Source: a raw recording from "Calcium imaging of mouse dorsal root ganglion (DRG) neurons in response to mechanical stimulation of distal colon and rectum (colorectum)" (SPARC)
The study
The authors image dorsal root ganglia (DRG) still connected to the mouse colorectum, to map where colorectal sensory neurons lie and how they respond to mechanical and chemical stimuli.

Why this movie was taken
It is one of many recordings across animals, spinal levels and stimuli, not chosen for what it shows. It films a live ex vivo L6 ganglion from a male mouse (20.8 weeks, zymosan group). VGLUT2 sensory neurons express GCaMP6f, which brightens when calcium rises. The file name suggests graded colorectal distension (probably steps from 15 to 60 mmHg); onset times are not recorded. Only a small share of a ganglion's neurons serve the colon. Top: widefield fluorescence, reduced in size. Bottom: the same field, aligned, showing each spot's rise over baseline relative to its surroundings (black none, white 5%), lightly smoothed in space and time. This panel hides field-wide changes, and focus shifts, movement or debris can light it up; rings or crescents during shifts are probably dust. The movie has 175 frames over about 35 s (timing inferred from this mouse's other recordings), one kept in 12, so brief events can be missed. Scale unknown.

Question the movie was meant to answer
Do any neurons in this ganglion change their calcium signal during the stimulus, and if so which, where and when?

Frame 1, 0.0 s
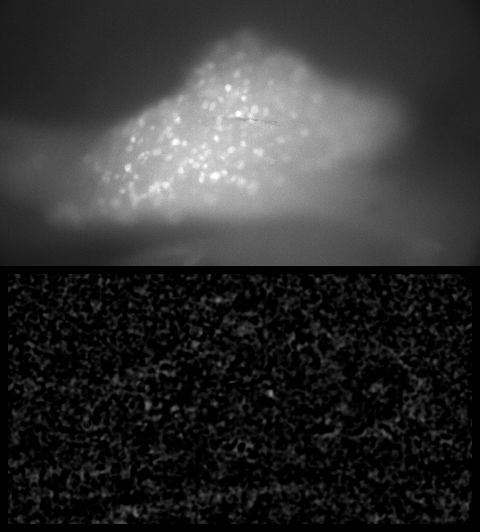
This L6 dorsal root ganglion holds the cell bodies of sensory neurons, each with one axon that splits toward the periphery and the spinal cord. A small minority supply the colorectum. When the gut wall is distended, stretch depolarises their endings through mechanically gated channels. If spikes form and travel up the nerve into the soma, voltage-gated calcium channels open there and GCaMP6f brightens within a fraction of a second, then fades more slowly as calcium is cleared. The experiment asks which somata report distension. In other work, zymosan in the colon produces colorectal hypersensitivity (PMC3477568), so thresholds could be lowered here, but one recording cannot show that.

The ganglion now appears mostly at rest. Dozens of VGLUT2 neurons stand out as round somata, packed on one side of the ganglion and blurring where its curved surface leaves focus. Their unequal brightness probably reflects differences in GCaMP6f expression, depth and resting calcium, so a bright soma is not necessarily a firing one. The relative-rise map is mostly low-level noise with two weak spots. One lies beside the end of a dark fibre on the ganglion, the other among the somata on the long sloping flank. Either could be a slightly active neuron or a small focus difference, and a single frame cannot decide.

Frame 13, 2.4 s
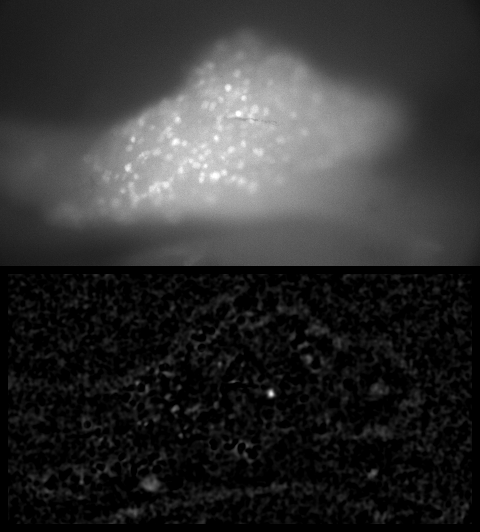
One soma-sized spot, probably a neuron, is loading calcium, while most of the ganglion's VGLUT2 neurons stay at resting calcium and no group brightens together. The spot beside the dark fibre climbs steadily over 2.4 s, and its fluorescence gains about 2 to 3% relative to its surroundings. The rise is compact and round, with no dark partner beside it and no matching change in the fibre's end, so a fibre uncovering brighter tissue is the weaker explanation. So slow a ramp does not look like one spike, because GCaMP6f in these neurons follows single spikes up to about 4 Hz (PMC6513768). It would suit sustained firing in a cell slightly out of focus, since no distinct soma outline is visible there.

The spot on the sloping flank fades over the same interval, as a cell clearing calcium would. A fainter, broader patch appears by 0.8 s at the ganglion's blurred lower edge and persists. It could be an out-of-focus neuron, but partial rings around many resting somata point to slight tissue or focus movement. Nothing yet marks the onset of distension, so none of these is a distension response.

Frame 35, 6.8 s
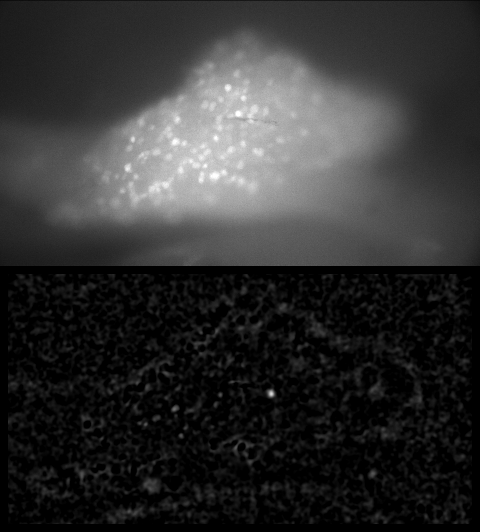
The active spot beside the fibre passes its peak, and a first small shift of the ganglion may mark the start of distension. The spot's fluorescence tops out near 3 to 4 s, about 6% above the level it later returns to, and by 6.8 s has begun to fall. Continued calcium entry for several seconds fits sustained firing, but it began before the shift, so it looks spontaneous rather than evoked by stretch.

At about 5.4 s the whole ganglion moves by a small fraction of a soma's width. A faint, blurred patch just inside the far upper flank, absent until then, appears by 6.0 s and holds. The rise is only about 1%, yet it is the largest new one in the ganglion at that moment. It could be an out-of-focus afferent driven by the first stretch, or a local tilt.

Beside it, on the far upper flank itself, a soft spot rises around 2.4 to 3 s and is gone by 6 s, as a brief episode of firing would. The few weak spots in the crowded region sit on already bright somata and are better explained by slight refocusing. The lower-edge patch weakens slowly.

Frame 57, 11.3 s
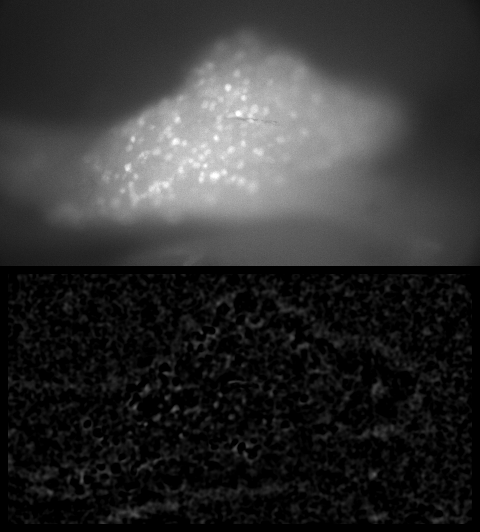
The active spot beside the fibre clears its calcium while another possible neuron, deeper and nearer the ganglion's upper end, rises and falls. The fibre spot dims smoothly from 6.8 s, is weak by 9 to 10 s and is nearly in the noise by 11.3 s. A decline over several seconds is slower than GCaMP6f recovery after one spike, so firing probably tapers off while pumps and intracellular stores catch up. It started before the ganglion shifted at 5.4 s, so it is not simply release of a stretch.

The upper-end patch is broad and dim. It appears near 7.0 s, holds until about 8.8 s and is gone by 9.7 s, with a fluorescence rise of about 1%. No other site in the ganglion follows that course, which favours an out-of-focus cell over movement.

The ganglion slips back at about 9.9 s. The faint patch just inside the far upper flank, present since the shift at 5.4 s, weakens over the next second and is absent by 11.3 s. Appearing and vanishing with the displacement suits an afferent responding to a held stretch of roughly 5 s, although local tilt would be timed the same way. Partial rings among the other somata look like slight motion.

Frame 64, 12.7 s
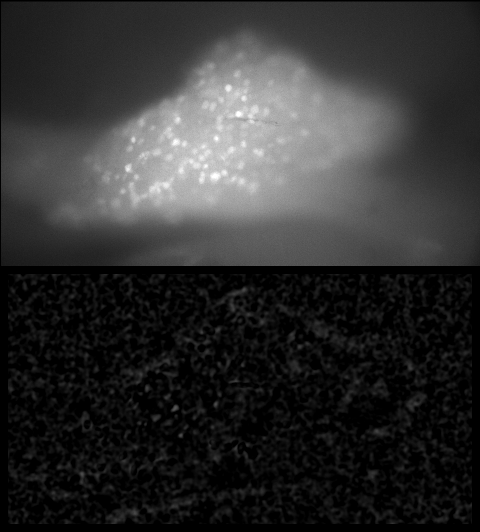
The ganglion is displaced a second time, and one faint candidate afferent may respond again, while the spot beside the fibre stays quiet. The tissue shifts at about 11.6 s and a little further near 12.7 s. The interval since the first shift is about 6 s, which would suit a stepped stimulus pulling on the attached nerve: published distensions in this kind of preparation are steps of 5 s (PMC6513768). In another distension recording of this ganglion, it shifts at nearly the same times.

The blurred patch just inside the far upper flank returns by 12.1 s, within about half a second of the shift. It is again the largest new rise in the ganglion, although only about 1%. Repetition makes stretch-evoked calcium entry more likely than a chance fluctuation, but a local tilt would repeat as well.

A few small, weak rises persist in the crowded region, each on an already bright soma. They neither climb nor decay together, so they look like cells sitting slightly differently in focus rather than a volley. The line along the fibre and the faint flank bands also change shape with the shift.

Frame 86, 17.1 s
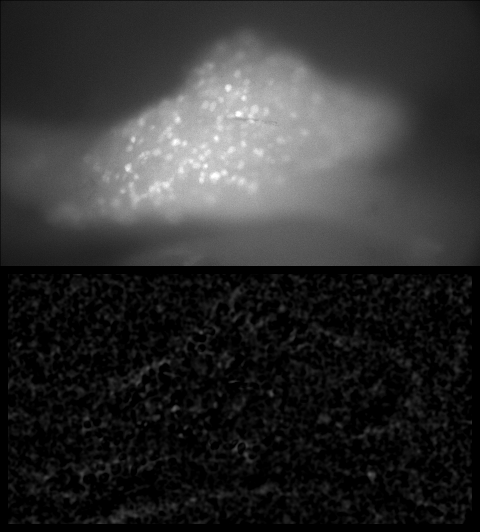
Two sites show rises that probably reflect calcium entry, while most of the ganglion stays quiet. The spot beside the fibre's end returns in the same place: it starts near 14.6 s, peaks at 15.3 s and is weak by 17.1 s. Its fluorescence gains about 3%, as a compact soma-sized spot. A rise within about 0.7 s and a fall over about 2 s is the asymmetry expected of a short burst of spikes followed by clearance, and a swinging fibre would not readily produce it. The line along the fibre barely changes.

The broader, dimmer patch near the upper end, active earlier near 8 s, also comes back. It climbs from about 13.5 s, peaks near 15.7 s and is almost gone by 17.1 s. Because it starts about a second before the fibre spot and rises more slowly, one shared movement does not explain both. Both begin 2 to 3 s after the ganglion's shift, in the middle of the displacement, so neither marks its onset.

The ganglion slips back at about 16.4 s, and flank bands and rings around resting somata strengthen afterwards, by 16.9 s. Both rises had peaked by then, so that movement did not cause them.

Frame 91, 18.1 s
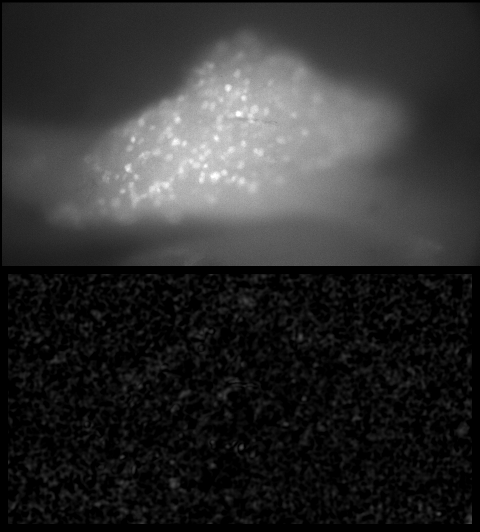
The last trace of the burst beside the fibre clears, and the ganglion is displaced a third time. The spot is weak until about 17.5 s, then is lost in the noise. This tail fits pumps and intracellular stores removing calcium after a short burst, with no renewed firing.

The flank bands and rings around resting somata persist to 17.7 s, fade by 17.9 s and are mostly gone at 18.1 s, when the whole ganglion jumps. The line along the fibre is redrawn as thinner streaks in that frame. The jump follows the second by about 6.4 s and is larger, and another distension recording of this ganglion jumps at the same time, so a pull through the nerve from a further distension step is the likeliest cause.

Faint broad patches appear with the jump, one at the very tip of the upper end and one at the lower edge. Both lie several soma widths from the earlier patches in those regions, so they do not weaken the case that the patch seen near 8 and 15.7 s was a deep neuron. No volley from the colorectum is evident in this frame.

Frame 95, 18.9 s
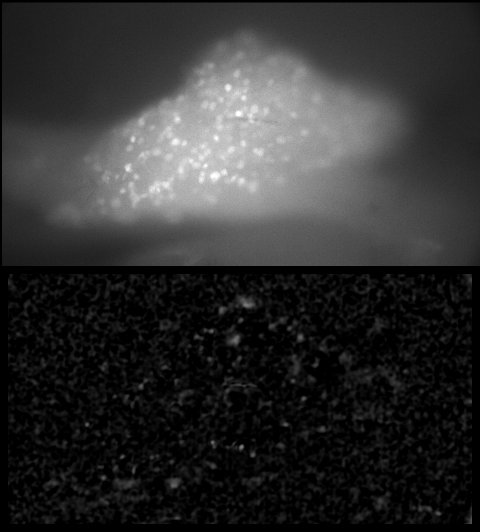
One neuron among the upper somata probably takes up calcium just after the third displacement, while movement explains most of the other rises. Over 0.8 s the patches at the upper end and lower edge strengthen together, weak spots gather on resting somata in between, and the line along the fibre sharpens again. Much of this shared change is already present at 18.1 s, when the ganglion jumps.

The upper soma behaves differently. Its fluorescence has hardly changed at 18.1 s, climbs at 18.3 and 18.5 s to about 2.7% and then holds. A delay of 0.2 to 0.4 s after the pull, a sharp rise and a plateau fit spikes arriving from a stretched ending and continuing through the hold. It is also the largest rise in the ganglion at this moment. In another distension recording of this ganglion at a different focus, the soma in this position brightened sharply near the first shift. These points make it a serious distension candidate, though some of its rise must be refocusing like that of its neighbours.

The earlier spot beside the fibre's end stays absent, so whatever drives these rises does not re-engage that site.

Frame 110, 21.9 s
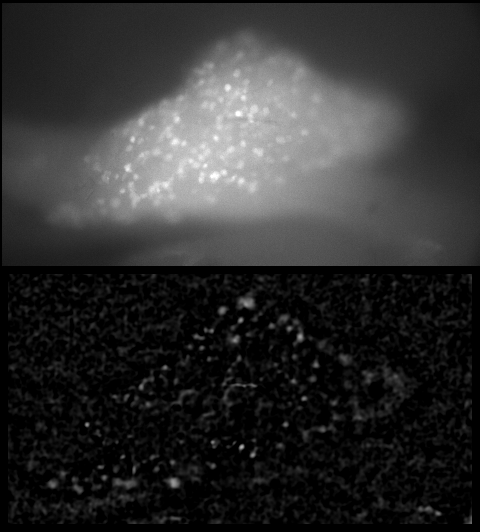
One neuron on the ganglion's long sloping flank probably fires a brief burst, among the clearest calcium-like events so far. A compact spot there is barely above noise at 19.9 s, strong from 20.3 to 20.9 s, dimmer at 21.3 s and about half its peak at 21.9 s. Its fluorescence rises roughly 3% within about half a second and then falls more slowly, as spikes opening somatic calcium channels followed by clearance would do. It lies where a spot was fading at the start of the recording, so the same cell was probably active then. Its neighbours do not follow, which argues against a shared focus shift. The burst comes about 2 s into the third displacement, so it does not mark the onset.

The deep patch below the ganglion's upper end also rises weakly near 20.5 to 21.1 s and dims by 21.9 s.

Elsewhere, small rises on resting somata, blurred patches at both margins and flank arcs strengthen and then hold while the fibre's line sharpens: a lasting tilt or refocus, not a colorectal volley. The candidate among the upper somata holds level, as continued firing through a held stretch would, but the displaced tissue holds level too.

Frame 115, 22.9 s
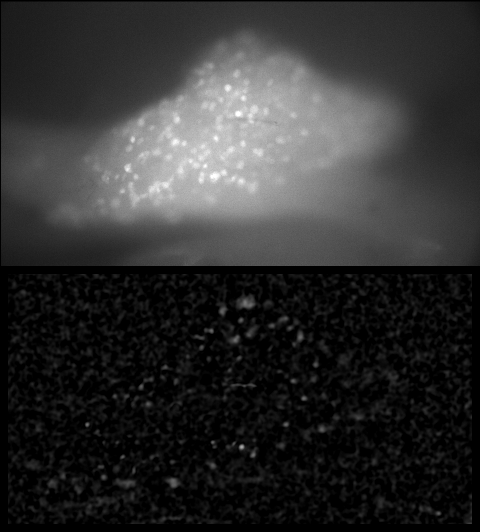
The ganglion slips partly back toward its earlier position at about 22.9 s, ending a displacement of nearly 5 s. The pattern of small rises holds until 22.7 s, then weakens within one sampled frame: the lower-edge patches, flank arcs and blurred far end all fade together, and the dark fibre looks crisper. Independent somata clearing calcium would not decay in such close step, so this supports the refocus reading for most sites. The length of the displacement matches the 5 s steps used with this kind of preparation (PMC6513768). The candidate among the upper somata dims over the same frames. A neuron whose stretched ending is released would do so too, so the dimming does not separate firing from movement.

A weak patch just beside that candidate brightens again near 22.5 s and persists at 22.9 s. It is the deep site that rose near 8, 15.7 and 21 s, so repeated brief activity in one out-of-focus neuron is plausible, though the rise is faint.

The flank cell dims further to about 22.7 s without quite reaching baseline. No volley from the colorectum appears.

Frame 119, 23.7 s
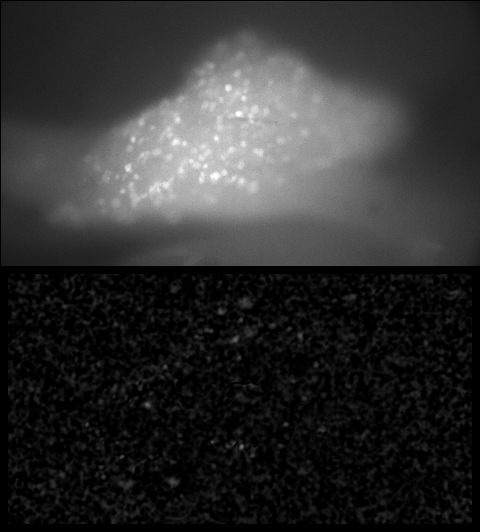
The ganglion keeps settling toward its earlier position or focus, while the flank neuron may take up a little more calcium. Between 22.9 and 23.7 s the rises on resting somata, the upper-end patches and those at the lower edge weaken gradually together, and the line along the fibre fades too. Because a non-neuronal strand changes in step with the cells, shared movement explains most of this better than many somata clearing calcium at once. The deep patch near the upper end dims gradually with the rest, so this episode alone would not identify a neuron.

The flank spot runs against the trend: it is weak at 22.9 s, stronger at 23.1 s, strongest around 23.3 s and only slightly dimmer by 23.7 s. It lies in the same place as the burst near 20.5 s, so it is probably the same cell firing again, more weakly. The second rise comes as the ganglion slips back, which leaves room for a small refocus. No soma outline stands out there, and no colorectal volley appears.

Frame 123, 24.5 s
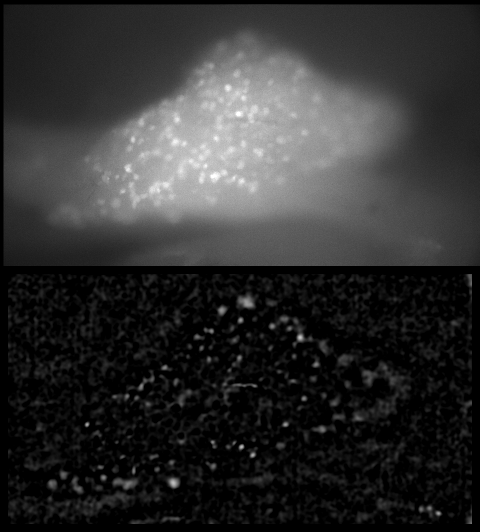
The ganglion makes its largest displacement yet, and most of what lights up is tissue cut differently by the focal plane. Many sites strengthen weakly at 24.3 s, and at 24.5 s dozens rise together. A strong colorectal volley could load many somata within 0.2 s, but only a minority should be colonic, and this rise includes both blurred margins, the fibre's line and strands of tissue outside the ganglion. The whole ganglion jumps by nearly half a soma's width and the dark fibre blurs.

This is the fourth displacement, about 6.4 s after the third, and each has been at least as large as the last. Another distension recording of this ganglion shifts at the same moment, so a rising series of distension steps pulling through the nerve fits much better than bath drift.

The flank spot dims slightly to 24.3 s but stays above noise and does not join the jump, which keeps a small calcium signal there plausible. The candidate among the upper somata still sits near its level before the jump at 24.5 s while most neighbours rise. It lagged the third jump in the same way, as a soma waiting for spikes to arrive might.

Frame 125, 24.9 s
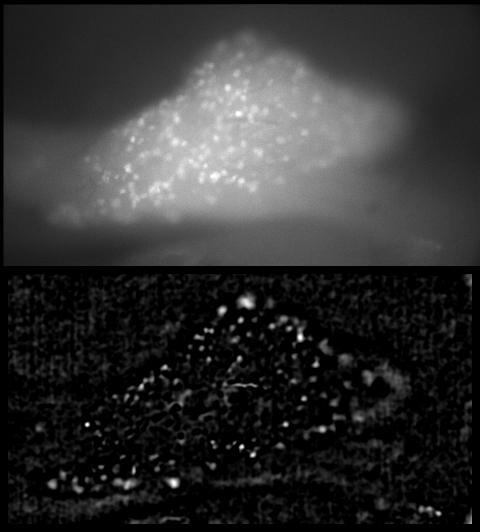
The ganglion settles into its new focal position, and one upper soma follows slightly later than the rest. From 24.5 to 24.9 s the same sites strengthen almost in step: somata on both flanks, blurred patches at the upper end and lower edge, an arc around the far end, and the fibre's line. Strands outside the ganglion persist with them. The fibre and outside strands carry no somatic calcium signal, so a shared displacement explains the pattern better than dozens of firing cells. Most of it was complete within about 0.2 to 0.4 s, and temporal smoothing stretches it into a ramp.

The candidate among the upper somata gains most of its brightness after 24.5 s, behind most other sites. The lag is short and its increase smaller than theirs, so it supports renewed stretch-evoked firing without proving it.

The sharpest rises are a compact spot near the ganglion's lower tip and another on its far upper flank. Either could hide real calcium entry, but both follow the common course. A cell that decays while the rest hold, or keeps climbing once they stop, would be more convincing.

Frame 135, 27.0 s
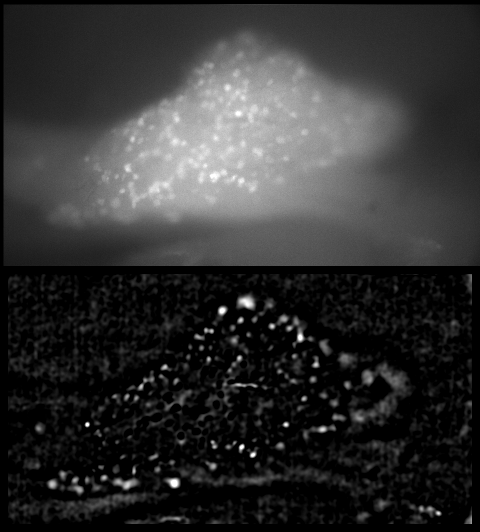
The ganglion holds its new position or focus, and the shared change masks most of what its VGLUT2 neurons may be doing. After a slight further rise, the sites around its margin hold almost level to 27.0 s. GCaMP6f would normally fade within a second or so unless spiking continued, so a calcium explanation would need dozens of cells firing steadily in step. The compact spot near the lower tip and the one on the far upper flank neither decay nor outgrow their neighbours, so they gain no support as colorectal responders. The upper soma also holds level, as it did in the third displacement.

The spatial pattern fits refocusing on a domed organ: somata near the edges gain signal, while many in the middle become dark centres with faint rims, as though the focal plane has moved from the crown toward the sides. The fibre's line persists, and bands in tissue below the ganglion strengthen slightly. The pull comes on abruptly and is then held, as a pressure step would be, and it recurs at the same time in another distension recording of this ganglion, so slow drift is unlikely.

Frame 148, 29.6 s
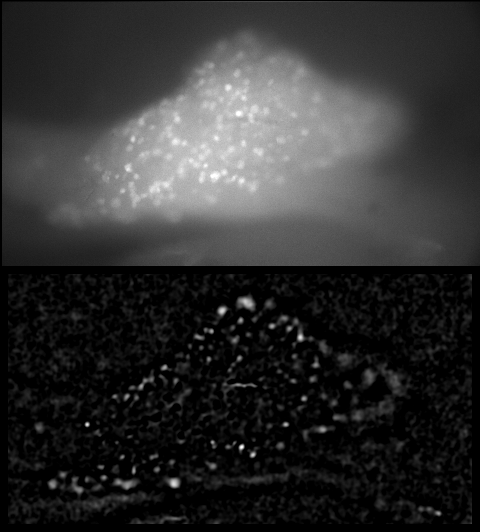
The flank neuron probably fires again while the ganglion is held displaced, and the displacement then ends. The compact spot on the sloping flank, where bursts were suspected near 20.5 and 23.3 s, jumps at 27.1 s, is strongest from 27.3 to 27.8 s and declines through 29.0 s. Its fluorescence gains about 2% within roughly 0.2 s while the raised sites around it barely change, and it is the largest new rise in the ganglion. A fast onset and slower decay fit a burst of spikes followed by calcium clearance. It comes 2.6 s into the displacement, much as the burst near 20.5 s came about 2 s into the previous one, so delayed firing during stretch and spontaneous firing are both possible.

The other raised sites hold until about 29.2 s. By 29.6 s somata on both flanks, the blurred upper end, the far-end arc, the fibre's line and bands below the ganglion have all weakened together, and the dark fibre is crisp again. The fibre and outside tissue cannot be clearing calcium, so this reversal strengthens the movement explanation for the rise at 24.5 s. The displacement lasts about 5 s, the length of the distension steps used with this kind of preparation (PMC6513768). Its end is probably the release of pressure.

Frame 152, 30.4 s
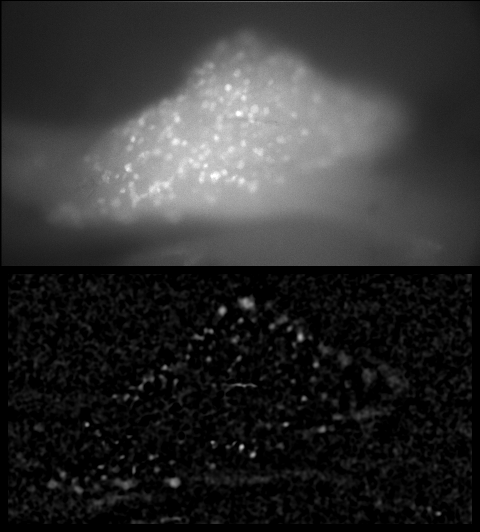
The ganglion keeps easing back toward its earlier position or focus, and no VGLUT2 neuron begins a new calcium rise. Somata on both flanks, the lower-edge patches, the far-end arc and the bands in tissue below it weaken together over 0.8 s, while the dark fibre becomes easier to follow in the fluorescence image. The gradual course suggests slow mechanical relaxation, although temporal smoothing could stretch a quicker step. The return is incomplete, since the upper-end patches and the fibre's line are still visible.

The compact spot near the tapered end, which had stayed bright at 29.6 s, now dims strongly with the rest, so it loses support as an active cell. The pair of lower somata fades less. Lingering calcium or low-rate firing could hold them up, but both sit on already bright cells, where a small residual displacement leaves the strongest signal. Neither climbs, so neither can be called a distension responder.

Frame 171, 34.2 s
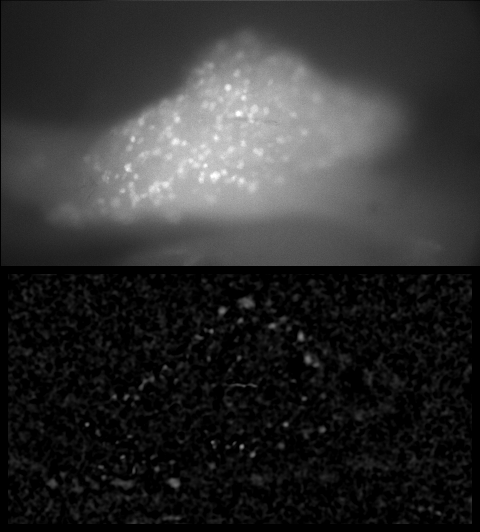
One VGLUT2 neuron on the ganglion's far upper flank is probably taking up calcium while the rest keeps relaxing. A soft spot just inside a weaker one already there is faint at 32.2 s, clear by 33.0 s and still strengthening at 34.2 s. Its fluorescence climbs roughly 3% over about 3 s, and no other site in the ganglion gains comparably. Over the same period the far-end patches and the bands in tissue below fade almost to noise, the upper-end and lower-edge patches dim, and the fibre's line weakens slightly. A cell that climbs against this shared decline fits sustained spiking that loads its soma, and its blurred outline would suit a neuron just out of focus.

A spot in exactly this place also rose and faded near 2 to 5 s. The same position brightens for several seconds in each of three other recordings of this ganglion, both distension and mucosal shear, and at different times relative to the stimulus. That pattern points to a spontaneously active cell and not to a local tilt. The present rise comes after the ganglion has been released, so it is not evoked by stretch. The pair of lower somata changes little and gains no support.

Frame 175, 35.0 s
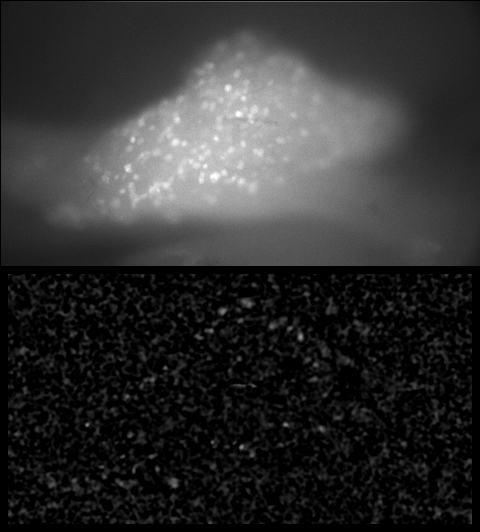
The neuron on the far upper flank probably slows or stops firing and begins to clear its calcium. Its spot holds at 34.4 s, dims at 34.6 s and is about half its peak by 34.8 to 35.0 s, while the soma-sized spot just above it stays bright. A climb over about 3 s followed by a clear fall within 0.6 s fits sustained firing that ends, then GCaMP6f decay. A diagonal band beside it along the curved margin strengthens as the spot fades, so a small tilt may contribute. The last frame is also noisier, perhaps because smoothing has fewer frames there.

Elsewhere the ganglion stays nearly relaxed, and its upper-end patches, lower-edge patches and fibre line show no new rises. The recording ends with no colorectal volley evident. The fibre-end cell, the sloping-flank cell and this far-flank cell gave the clearest isolated calcium signals. The soft patch just inside the far upper flank and one upper soma are the sites whose changes followed the ganglion's displacements most closely, which makes them the better distension candidates.

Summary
L6 sensory neurons send axons to peripheral targets, and a minority supply the colorectum. Stretch opens mechanically gated channels in their endings. If spikes reach the soma, calcium enters and GCaMP6f brightens, then fades as calcium is cleared.

Here most VGLUT2 neurons stayed near resting calcium for 35 s, and a few soma-sized sites changed alone. A cell beside a dark fibre's end rose to about 6% near 3 to 4 s, cleared by about 11 s and fired a shorter burst at 15.3 s. A sloping-flank cell was fading at the start and burst near 20.5 and 27.3 s. A far-upper-flank cell rose weakly near 2.4 to 3 s and by about 3% between 31 and 34.2 s.

The ganglion itself was displaced four times, at about 5.4, 11.6, 18.1 and 24.5 s, each time for roughly 5 s, with the last the largest. Another distension recording of this ganglion shows displacements at nearly the same times, and two mucosal shear recordings show only one long shift. The movements are therefore probably the distension steps acting through the nerve. From 24.5 to about 29 s they refocused the whole ganglion: somata around the margin, the fibre and outside tissue rose together, and central somata became dark with pale rims.

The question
The movie gives a partial answer. Stimulus times are not recorded, but the displacements probably reveal them. Two sites follow them. A soft, blurred patch just inside the far upper flank rises about 1% within roughly half a second of the first and second displacements (visible at 6.0 and 12.1 s, absent at 11.3 s) and is raised again in the last two. An upper soma rises about 2.7% at 18.3 to 18.5 s, slightly after the third displacement, holds, dims on release and rises again just after 24.5 s. Both positions also brightened around the first displacement in the other distension recording. They are candidate responders, not proven ones, because tilt of the tissue has the same timing.

The fibre-end and far-flank cells fired before, or after, the displacements and look spontaneous. The sloping-flank cell burst about 2 to 3 s into the last two displacements, so its link to stretch is open. The widespread rise at 24.5 to 29 s, shown at 27.0 s, should not be counted as a neuronal response, and it could hide weak ones.

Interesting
1. The ganglion's own movement works as a stimulus clock. I am fairly sure that it reflects distension, since it repeats across recordings in steps of about 5 s, the length used with this kind of preparation (PMC6513768). Recording pressure alongside the images would confirm it.

2. Several cells rose and fell over seconds without following the stimulus. The far-upper-flank position did so in all four recordings of this ganglion that were compared. This could be spontaneous firing, perhaps favoured by zymosan, which one animal cannot show. My confidence that these are calcium events is moderate to high. Recordings without distension in zymosan and control mice, with and without tetrodotoxin (some DRG neurons resist it), would test this.

3. The patch inside the far upper flank also brightened at the onset of mucosal shear in one recording. It could be a muscular-mucosal afferent, a class that answers both stimuli (PMC6513768). My confidence is low. Repeating both stimuli at its focal depth, with retrograde labelling from the colon and a calcium-insensitive reference dye, would test this.

